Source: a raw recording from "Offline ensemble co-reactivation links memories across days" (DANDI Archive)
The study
The authors image neurons in dorsal CA1 of the mouse hippocampus with a head-mounted miniature microscope, alongside EEG and EMG. Mice explore a neutral chamber, receive weak or strong foot shocks in another chamber two days later, and are then tested in the shock, neutral and a novel chamber. The study asks whether group activity of neurons after learning relates to linking memories across days.

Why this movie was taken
It is one of many recordings, an excerpt of a home-cage session shortly after the first neutral exposure and before any shock; it was not chosen for what it shows. Freely moving adult male wild-type C57BL/6J mouse Ca_EEG3-4; AAV1-Syn-GCaMP6f (brightens with calcium when neurons fire), one-photon imaging through a GRIN lens. Left: fluorescence, blood vessels dark. Right: change from each pixel's 25th percentile in this clip, -4.6% (black) to +45.1% (white); active neurons are bright spots, but brain movement can also outline vessels. 173 frames, 0 to 57.75 s, about 0.33 s apart, each averaging 10 raw frames; pixels binned 2x2; no motion or bleaching correction. Scale not recorded. No stimulus. Scored quiet wake 10.9–16.7 and 28.9–34.7 s; otherwise wake.

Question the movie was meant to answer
Which CA1 neurons are active in the home cage after the neutral exposure, when, and does activity differ between wake and quiet wake?

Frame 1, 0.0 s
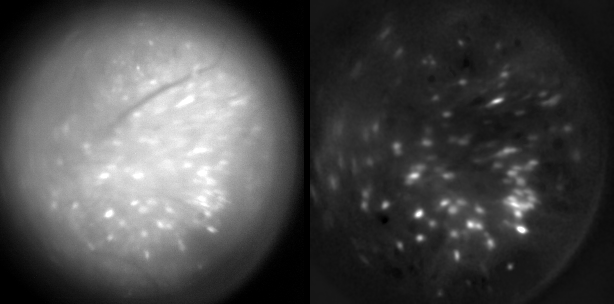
Dozens of CA1 neurons hold raised calcium at once as the clip opens, with the mouse scored awake. Discrete, soma-sized spots stand above their own low baseline, densest in one cluster near the lens margin and scattered across the adjoining tissue. Many labelled cells may be silent and unseen.

Dorsal CA1 is a sheet of mostly pyramidal cells, driven by CA3 and entorhinal input and restrained by local interneurons. Synapsin-driven GCaMP6f can label both classes, so brightness alone does not identify a cell. Spikes open voltage-gated calcium channels; calcium binds the sensor, and fluorescence outlasts the spikes by hundreds of milliseconds. Each spot therefore reports recent firing, probably bursts. A blood vessel crosses the tissue as a dark line because haemoglobin absorbs light.

In other work, CA1 cells encode place during exploration, and ensembles reactivate during sharp-wave ripples in quiet wake and sleep. This clip, after neutral exposure and before shock, can show which cells fire together and whether that changes in quiet wake. One frame cannot separate a synchronous burst from overlapping decays. The vessel is not strongly outlined in the change signal, so movement alone is unlikely to explain these compact spots.

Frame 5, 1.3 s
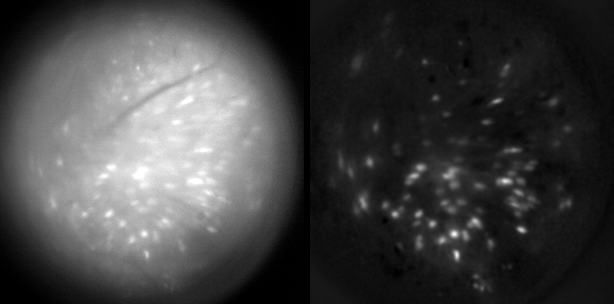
CA1 activity is passing from one set of neurons to another while the mouse stays awake. Across 1.3 s, much of the dense cluster near the lens margin dims, along with the very bright cell beside it, as expected if those neurons fired before or around clip onset and are now clearing calcium. Other cells start later: a round soma in the lower group brightens by 0.7 s and then begins to fade, while a neuron at the cluster's inner edge climbs until 1.3 s, and further cells appear in the lower group only at the end.

These staggered rises favour overlapping transients over one field-wide burst, although the cluster's shared fade leaves room for local co-firing. Neighbours change in opposite directions while the vessel holds its place, so movement is a poor explanation. The slow fades probably reflect bursts or some continued firing, because GCaMP6f usually falls faster after a single spike. Shifting input together with local inhibition could select successive cells, but without the mouse's position, place coding remains a guess.

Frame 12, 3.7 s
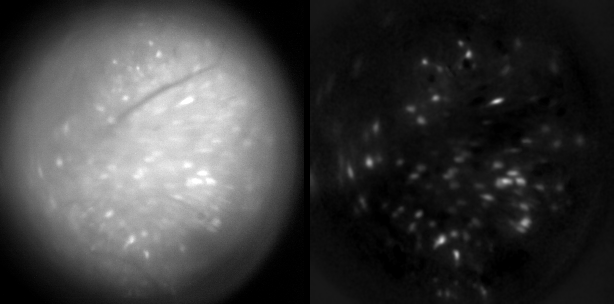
CA1 population activity crests by about 2.0 s and then thins, while a smaller, different set of neurons takes over with the mouse still awake. In the lower group, a round soma fades as its immediate neighbour climbs to a high plateau at about 2.0–3.0 s, then decays but stays bright at 3.7 s. Many surrounding somata dim together, as does the haze between them, which probably mixes neuropil and out-of-focus calcium signals.

In the cluster near the lens margin, a neuron beside the persistently bright cell rises by 2.7 s and another joins by 3.4 s, along with cells at the cluster's outer edge. Several neurons beyond the vessel also brighten by 3.4–3.7 s, so new recruitment is not confined to one patch. This supports sequential turnover, with shifting excitation and inhibition a likely cause. A small focus change could add to the shared dimming, but not easily to these staggered, opposite changes between neighbours.

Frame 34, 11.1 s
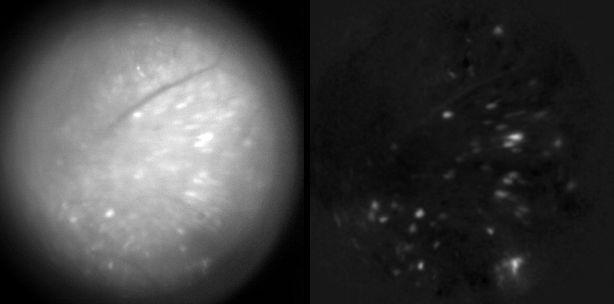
CA1 activity keeps turning over through the last seconds of wake, and by 11.1 s fewer neurons hold raised calcium, particularly beyond the vessel and on the side away from the persistent cluster. In the lower group, one soma peaks near 5.0 s and a close neighbour near 6.0 s, as a pair forms between vessel and cluster. Around 8.7 s, roughly ten lower-group cells and the haze around them are raised together, then most fade by 11.1 s. This suggests a brief local co-recruitment, probably by shared input, within the sequential turnover.

One vessel-side neuron peaks near 9.7 s and decays. By 11.1 s a branched patch with a halo lights up in previously quiet tissue near the lens margin; it could be a soma with dendrites, or several overlapping cells. The 5.0 s soma brightens again, so cells can re-enter.

Quiet wake began only 0.2 s ago, so this thinning mostly reflects earlier wake. The vessel's faint outline suggests slight movement, too little to explain these cell-by-cell changes.

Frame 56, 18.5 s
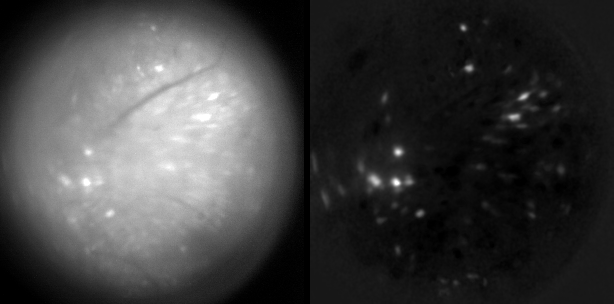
CA1 neurons stay active throughout this quiet-wake bout, then the set of cells changes around its end. At 12.4–13.4 s, somata across much of the field hold raised calcium, many of them new since 11.1 s, so quiet wake does not silence this population. Activity then becomes sparser by 16.1 s. The branched patch has largely faded by 14.8 s, while a round lower-group soma stays bright before declining, probably through repeated firing.

A small knot of cells beyond that soma is already rising at 16.1 s, before wake resumes at 16.7 s. One cell there is intense by 17.1 s, and flanking neighbours join by 18.5 s. A cell nearby that was active at 12.4 s fires again, and neurons near the vessel's outer end strengthen too. Shared input is a likely cause, but the early start argues against a simple wake-onset switch. Sharp-wave ripple reactivation remains possible during the bout, but these frames are too slow to resolve it without EEG.

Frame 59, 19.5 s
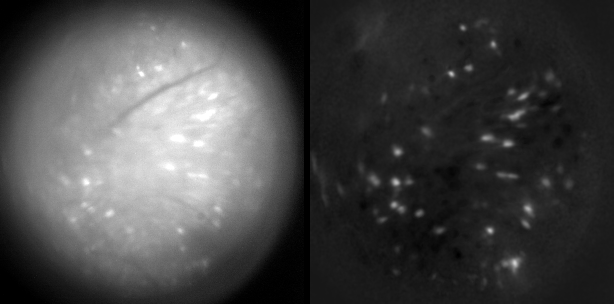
CA1 recruits a new, widely scattered set of neurons within about a second, nearly 3 s into renewed wake, while the knot that led at 18.5 s clears its calcium. The knot's intense cell and its flanking neighbours dim steadily, but two cells just below them rise in turn, at 18.8 and 19.1 s. Over the same second, a pair of somata between knot and vessel-side cluster brightens, as do cells toward the opposite margin and two beyond the vessel. The branched patch near the lens margin that was active at 11.1 s lights up again at 19.1 s and strengthens by 19.5 s with the same shape, so the same soma with dendrites, or the same overlapping cells, has re-entered.

This is the broadest recruitment since wake resumed, which suggests shared input, possibly with changing behaviour. Several cells keep climbing across consecutive frames, so repeated or staggered firing is more likely than one synchronous volley. A small tissue shift brings faint vessel-like streaks and dark edges, but cannot easily make compact new spots in separate places as others fade.

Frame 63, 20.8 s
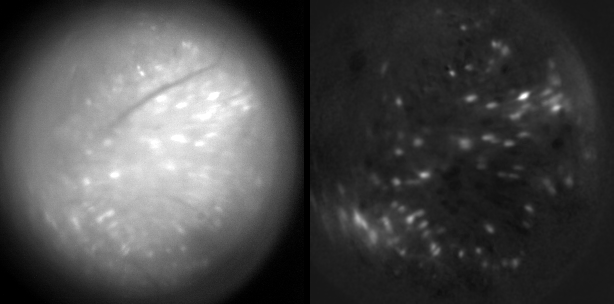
CA1 recruits a larger second wave of neurons about 4 s into renewed wake, as the set that was active at 19.5 s clears its calcium. The older somata only fade at 19.8 s, and the branched patch near the lens margin is almost gone by 20.8 s. New cells emerge at 20.1 s and most climb through 20.8 s: a crowded band at the margin beyond the lower group, somata within and below that group, one intense cell beside it, and a soma toward the tissue centre. The vessel-side cluster joins by 20.5 s, and its brightest neuron strengthens again.

Onsets within about 0.7 s across distant patches suggest shared excitation, probably with repeated firing, since one GCaMP6f transient would rise faster. The marginal band's streaks and haze may mix dendrites, neuropil and lens-stretched somata. Slight movement marks the lens rim, but retained cells stay in place while neighbours appear. This wave now exceeds the 19.5 s recruitment in breadth.

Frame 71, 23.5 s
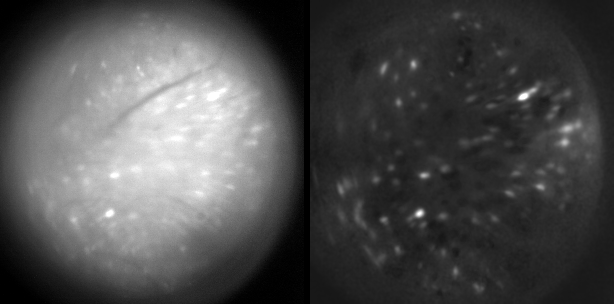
CA1 hands activity from the broad wave to a different, mostly fainter set of neurons, still in wake, 4–7 s after quiet wake ended. From 21.2 to 22.2 s the marginal band beyond the lower group and many somata within and below that group lose part of their calcium, as do cells between the two groups, and the band keeps fading to 23.5 s. Two neurons go the other way: the lower-group soma that stayed bright through quiet wake becomes intense again by 22.2 s, and the vessel-side cluster's brightest cell stays high, with signal extending from it by 23.2 s, perhaps a close neighbour or a dendrite. Their persistence probably means continued bursting, since sensor decay alone should dim them.

Recruitment then moves to tissue beyond the vessel, where two somata strengthen in turn, and to the lens margin next to the vessel-side cluster. There, haze appears at 22.2–22.5 s and compact cells sharpen by 23.2 s, with scattered somata further along, probably through local shared input. The haze likely mixes neuropil and out-of-focus cells.

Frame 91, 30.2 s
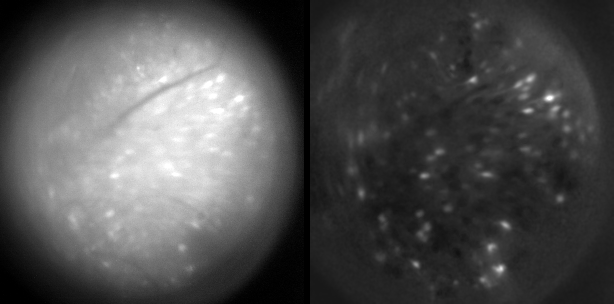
CA1 passes activity through a local burst of co-recruitment in late wake, then engages two new patches just before quiet wake is scored at 28.9 s. Beyond the intense lower-group soma, a knot of neurons builds from 24.5 s, peaks near 26.5–26.9 s and is clearing by 27.9 s. Shared input and repeated firing probably sustain that build-up of more than 2 s. The vessel-side cluster's brightest cell stays high until about 26.9 s, outlasting the signal extending from it, which favours a separate neighbour over a dendrite.

Activity is sparser by 27.9 s. A pair of marginal cells beside the cluster and a hazy patch at the far margin then begin to rise by 28.2–28.5 s and are bright by 29.2 s; by 30.2 s one of the pair is intense, cells near the vessel's outer end have joined, and the patch resolves into compact somata. Both patches start about half a second before the scored change, which argues against quiet-wake onset as their trigger, and quiet wake again does not silence CA1. Movement outlines the vessel here, so faint nearby streaks are unreliable.

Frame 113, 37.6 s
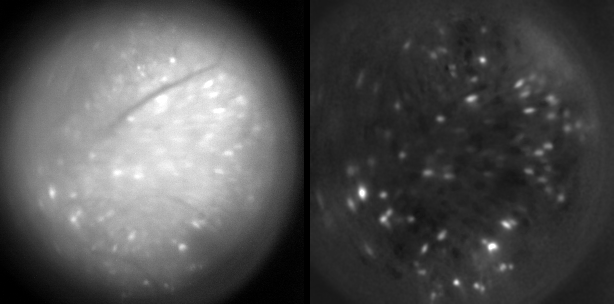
CA1 co-recruits a broad set of neurons 1.3–2 s into this quiet-wake bout, stays highly active to its end, and carries that level into the first 3 s of renewed wake without a clear step at 34.7 s. Between 30.2 and 30.9 s a band of central neurons brightens with the haze between them, more than tripling the area of raised calcium there, then subsides by about 32 s. Cells at the margins and beyond the vessel rise within the same second. The tissue barely moves, so shared excitation is likely; a sharp-wave ripple could supply it, but only the EEG could show one. A more scattered rise follows at 33.2–34.2 s.

Beyond the vessel, one neuron is intense by 30.9 s and its neighbour by 32.2 s; both then dim, and a third rises from 35.6 s. A central pair strengthens from 33.6 s, spans the state change and is fading by 37.6 s, when a cell beside the vessel brightens. The far-margin somata dim by 31.6 s and flare by 35.3 s. A neuron at the margin opposite the vessel-side cluster is bright from about 30.6 s and stays high through several separate rises, which suggests repeated bursts.

Near the vessel's outer end, a smooth glow builds to a peak near 34.2 s and is fading by 37.6 s, probably calcium in out-of-focus neuropil or a blurred cell, though a blood-volume change could contribute.

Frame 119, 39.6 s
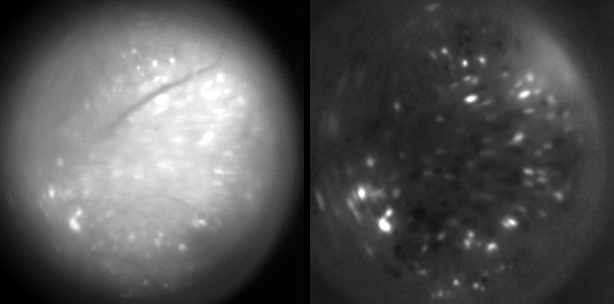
CA1 recruits several separated patches 3–5 s into renewed wake, with firing passing between close neighbours. Near the vessel's outer end, one soma brightens from 37.9 s and peaks near 38.3 s; as it dims, the cell beside it becomes intense by 39.3–39.6 s. A neuron against the vessel, already active, strengthens over the same final second, and another in the tissue inward of this patch rises from 38.9 s. Beyond the vessel, a new soma climbs from 38.3 s beside one that was already active.

Next to the persistently bright margin neuron, a pair strengthens from 38.3 s; one cell keeps climbing while its partner fades, so they fire at least partly independently. The central pair's remnant and an intense lower-group soma clear calcium meanwhile. Shared input with local inhibition could explain this, but remains a guess.

The smooth glow near the vessel's outer end rebuilds from about 38.3 s, so its earlier fade was a pause. Its rise alongside nearby somata favours out-of-focus neuropil calcium, though focus or blood-volume changes remain possible.

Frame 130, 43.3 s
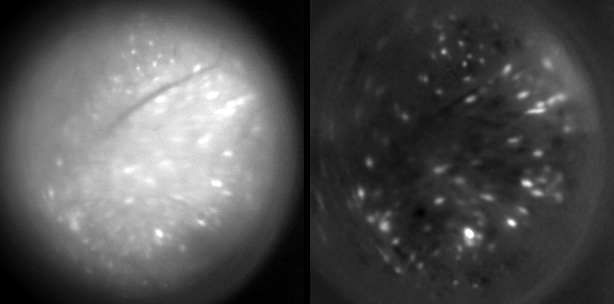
CA1 runs a brief co-recruitment in the lower group, then spreads activity to scattered neurons across the field, 5–9 s into renewed wake. Several adjoining lower-group somata brighten together from 41.0 s and are intense by 41.6–42.0 s, with a fainter chain of cells reaching inward. They lie apart from the lower-group cells that fired together at 8.7 s, so a different local set is engaged. The chain then fades, and by 43.3 s one soma clearly outshines its neighbours. Shared input probably started this, with continued bursting in that one cell.

The margin neuron bright since about 30.6 s loses more than half of its raised calcium, gradually from about 40.3 to 43.3 s. That is slow for sensor decay alone, so its firing probably tapered rather than stopped abruptly.

By 42.6 s, new cells appear beyond the vessel and elongated signals light up near the margin below its outer end, perhaps overlapping somata or dendrites stretched by the lens. Several central cells and one against the vessel follow by 43.3 s. The smooth glow wanes as these sharp cells emerge. Slight movement darkens the vessel, but cannot easily explain such staggered, compact changes.

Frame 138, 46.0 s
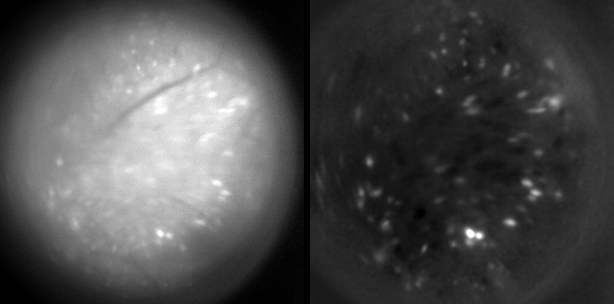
CA1 sets off a local co-recruitment near the lens margin opposite the vessel's outer end, then narrows its activity to a few strong cells, 9–11 s into renewed wake. Two central neurons lead, one peaking near 43.6 s and its neighbour still bright at 44.3 s. By 44.3 s several adjoining marginal cells have brightened together, including a bent signal that is probably two overlapping somata, with a hazy patch further along the margin. Shared local input probably drove this, and the fade through 46.0 s suggests that firing tapered as calcium cleared.

A soma against the vessel's outer end peaks around 43.6–44.0 s and then dims, while a pair further along the vessel strengthens. In the lower group, the dominant soma stays intense, and a dim cell touching it, which had also joined the burst at 41.6–42.0 s, climbs again from 45.0 s to become intense by 45.7 s. The first cell does not fade as its neighbour rises, so this is joint bursting rather than a handover. The wider thinning could include some focus shift, but focus cannot easily explain that cell-specific rise.

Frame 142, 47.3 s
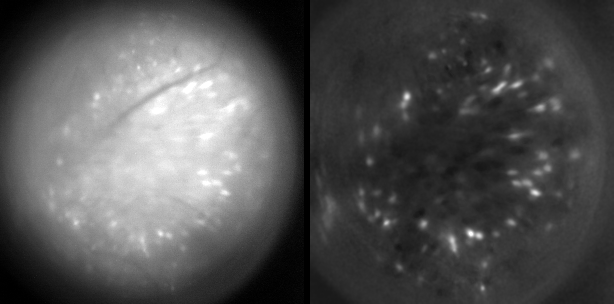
CA1 recruits neurons across widely separated patches within about 0.7 s, 12–13 s into renewed wake, reversing the thinning seen at 46.0 s. An elongated central signal leads, rising from 46.3 s and peaking near 47.0 s. Two neurons along the vessel's inner side and one beyond the vessel emerge faintly at 46.7 s and are intense by 47.3 s, the latter with neighbours beneath it. Several cells also join the two already bright between the vessel's outer end and the lower group.

Beside the lower-group pair, a narrow signal appears at 47.0 s and strengthens, probably a soma with a dendrite or lens-stretched cells. The pair itself dims gradually, so its joint bursting is probably tapering as calcium clears.

The near-common onset suggests shared excitation, with an early leader and continued climbing favouring staggered or repeated firing over one volley. Retained cells and the vessel stay nearly in place, so movement is a weak alternative.

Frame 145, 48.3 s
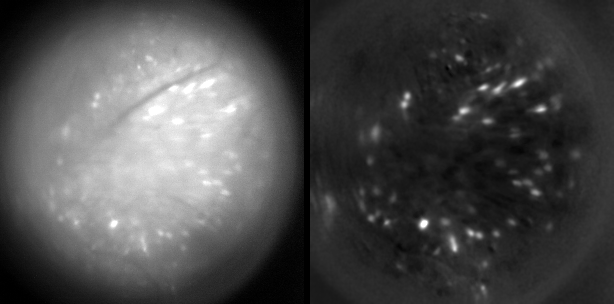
CA1 shifts its strongest activity to neurons near the vessel and to one lower-group cell, 13–14 s into renewed wake, while the patch between the vessel's outer end and the lower group clears its calcium. The lower-group soma, only moderate at 47.3 s, becomes the field's most intense by 48.0 s. Its climb across successive frames probably means a sustained burst.

On the vessel's inner side, a third neuron joins the two already active. Deeper in the tissue, one soma strengthens from 47.7 s and another emerges at 48.0 s, bright by 48.3 s. These staggered onsets suggest shared local excitation recruiting cells at different times. Beyond the vessel, the bright cell dims as the neighbour beneath it strengthens, another handover between adjacent cells.

The fading elongated central signal now resolves into two parallel bands, so it probably includes two adjacent cells. The lower-group pair keeps dimming, but the narrow signal beside it persists. Slight movement adds faint streaks, but cannot easily brighten these somata while others fade.

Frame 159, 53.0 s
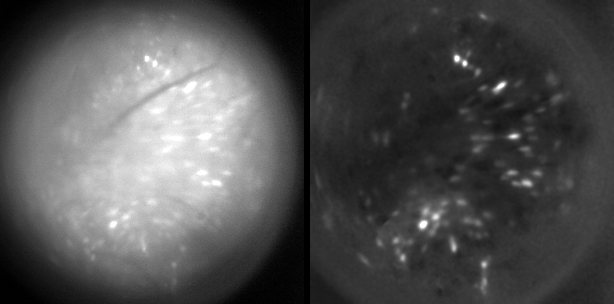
CA1 thins to one of its sparser levels by 52.4 s, with a few neurons already climbing to intense firing, then starts a local burst across the lower group about 18 s into renewed wake. That group's intense soma stays bright to about 49.7 s and dims through 52.4 s; by 53.0 s the same cell flares again, with many adjoining somata and a broad haze that probably mixes neuropil and out-of-focus calcium. A few faint neighbours precede it by 52.4 s, but most brighten within about 0.6 s, faster than most earlier build-ups, which suggests strong shared excitation. A general focus change would not confine itself to this patch.

Elsewhere, firing is staggered. Beyond the vessel, one soma leads from 48.3–49.0 s, its neighbour follows by 50.7 s, and both are intense by 53.0 s. Along the vessel's inner side, the flanking cells fade while the middle one strengthens from 51.4 s. The patch between the vessel's outer end and the lower group re-enters from 51.4 s. A cell inward of it becomes intense by 52.4 s with a thin trailing signal, perhaps a neurite or aligned neighbours.

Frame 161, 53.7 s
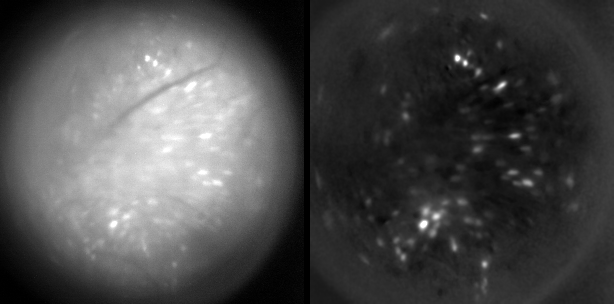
CA1 largely sustains the lower-group burst for the next 0.7 s, about 19 s into renewed wake, while a few scattered neurons begin to rise. The leading soma and the cell beside it stay intense, and the flanking somata all remain bright at 53.7 s, losing less than a tenth of their contrast with the surrounding tissue. That is a small loss for cells that had fallen silent, so most of them probably keep firing. The haze dims more, but the background dims across the field at the same moment, so much of that drop is probably slight movement or defocus.

On the vessel's inner side, cells lose some calcium together, including the intense one with the trailing signal. A soma just below the central elongated signal holds or strengthens as that signal fades, so the two differ in timing. A marginal cell outward of the outer patch emerges, and one beyond the vessel's inner end climbs clearly from 53.4 s. The paired somata beyond the vessel remain bright.

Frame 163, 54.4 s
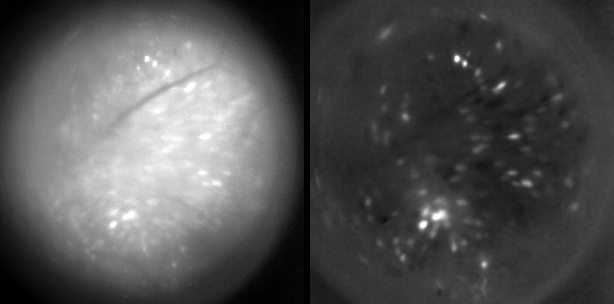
CA1 keeps the lower-group burst going about 20 s into renewed wake, shifting its strongest firing from the leading soma to the cells beside it. The signal next to the leader strengthens slightly at 54.1 s, then becomes intense and broader by 54.4 s as a touching neighbour joins, while the leader dims a little. Haze spreads again around them, and several of the original flanking cells taper, so the burst passes to new members rather than restarting from rest. Fresh local excitation of that pair is the likely cause, with the haze mixing neuropil and out-of-focus cells.

Elsewhere, firing mostly tapers. The intense inner-side cell, the one against the vessel and the outer patch lose calcium gradually, while the pair beyond the vessel stays bright. The soma below the central elongated signal now fades too, so its earlier hold was brief. A few cells on the side opposite the outer patch strengthen weakly. The surrounding background also lifts, so a small focus shift could contribute to these weak gains, but less easily to the sharp lower-group rise.

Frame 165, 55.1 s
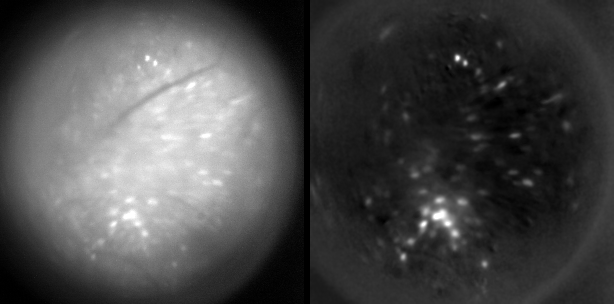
CA1 spreads the lower-group burst to more neurons about 20 s into renewed wake, while its former leading soma steps down. The intense touching cells stay high. From 54.7 s two somata outward of them brighten in a short chain and are intense by 55.1 s, as two on the inner side and a few near the margin strengthen. The leader dims over the same frames, so it has probably slowed its firing while its neighbours burst. Recurrent CA1 excitation is sparse in other work, so shared CA3 or entorhinal input is a likelier cause than cell-to-cell spread. A faint haze reaching inward probably adds neuropil calcium.

Elsewhere, most cells keep losing calcium, including those along the vessel's inner side and the outer patch. The background darkens too, with fine streaks, so slight movement or defocus probably exaggerates this fade but cannot explain the local gains. A thin signal near the vessel's outer end lies where an elongated one was already active, so it is probably a neurite or a lens-stretched cell rather than a movement streak.

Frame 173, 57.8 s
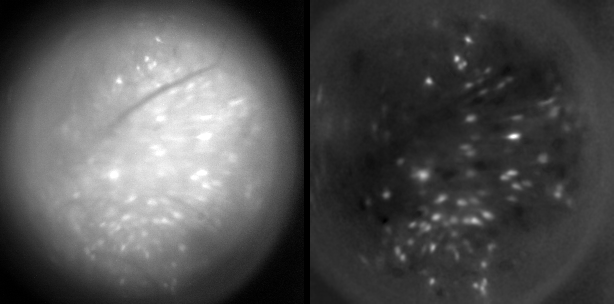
CA1 trades its concentrated lower-group burst for activity spread over much of the field, 21–23 s into renewed wake. The burst holds at 55.4 s, then the touching cells and their haze lose calcium from 56.1 s, leaving many moderately active somata. Most have probably slowed their firing without falling silent.

Recruitment moves in steps. From 55.7–56.1 s a soma with a short, thin extension, perhaps a dendrite, lights up inward of the vessel, as does a cell flanking the lower group. Patches at two lens margins peak near 56.7 s, and a new soma beyond the vessel follows. By 57.8 s two inner cells are intense, one with a halo, and a marginal neuron beyond the vessel has joined as the old pair there dims. Shifting input is likely, though a brighter background may exaggerate weaker late gains.

The thin signal near the vessel's outer end persists throughout, which again favours a neurite or lens-stretched cell. Across the clip, turnover continues in both states, without a step common to both quiet-wake bouts.

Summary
Dorsal CA1 neurons fire when CA3 and entorhinal excitation outweighs local inhibition. Calcium enters with the spikes and GCaMP6f reports it, outlasting the firing. Here, changing sets of neurons take turns within a population that never falls silent.

Dozens of cells hold calcium at 0 s, densest beside the lens margin, then activity thins by 11.1 s. In the first quiet-wake bout many somata are active at 12.4–14.1 s, but by 15.8–16.1 s the clip reaches its sparsest point. After wake resumes, scattered cells join by 19.5 s and a broader wave by 20.8 s. A local knot peaks near 26.5–26.9 s. In the second quiet-wake bout (28.9–34.7 s) a broad set centred on the middle of the field lights up together at 30.2–30.9 s, and activity stays high into wake, until about 44 s. Later wake alternates sparse moments (46.7, 52.4 s) with local bursts, notably at 53.0–55.4 s, before activity spreads by 57.8 s. Close neighbours often rise and fall separately and the tissue shifts by less than a pixel, so movement alone cannot explain these sequences. Shared, shifting input is the likely cause, but was not measured.

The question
Partly answered. The movie shows where and when neurons are active: the marginal cluster at 0 s, scattered cells at 19.5 s, central cells at 30.9 s, marginal and vessel-side patches at 39.6 s, vessel-side cells at 48.3 s, and the lower group at 53.0–55.4 s.

It shows no consistent difference between states. Of 199 bright spots, about 9 are strongly active at a time in the first quiet-wake bout and 18 in the second, against about 16, 12 and 18 in the three wake periods, so the bouts differ more from each other than from wake. In other mice, CA1 calcium events are more frequent in running than in quiet wakefulness [PMC6435325]; here wake is not divided into running and stillness. Two bouts of under 6 s cannot exclude modest differences in rate or synchrony. Nor does the clip link activity to the neutral exposure. Cell pairs that rose together in a one-minute excerpt of that session were no more likely to do so here than pairs from a later novel chamber (correlation of pair strengths about 0.01 for both), but pairing is weakly stable even within this clip (0.04), so the test is weak.

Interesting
1. The lower tissue co-activates at 8.7, 41.6–42.0 and 53.0–55.1 s, but with essentially different cells each time: the patterns do not overlap between events, whereas two moments of the last burst do. Single units can re-enter, as the branched patch does at 11.1 and 19.5 s. The non-repetition is clear; changing location or input is a guess. Motion-corrected cell extraction over the whole session, with position tracking, would test it.

2. The two quiet-wake bouts behave differently: the first ends in the clip's sparsest moment, while the second holds an abrupt, broad co-recruitment about 1.3–2 s after it begins. Ripples, arousal or posture could cause this. The contrast is certain, its cause is not. Aligning many bouts to EEG, EMG and video would test it.

3. One marginal neuron stays bright from about 30.6 s and loses more than half of its raised signal over 40.3–43.3 s, spanning quiet wake and wake. Its signal dips and rises again several times, which favours repeated firing over slow calcium clearance alone; whether it is a pyramidal cell or an interneuron is unknown. Cell-type labelling and simultaneous electrical recording would settle this.

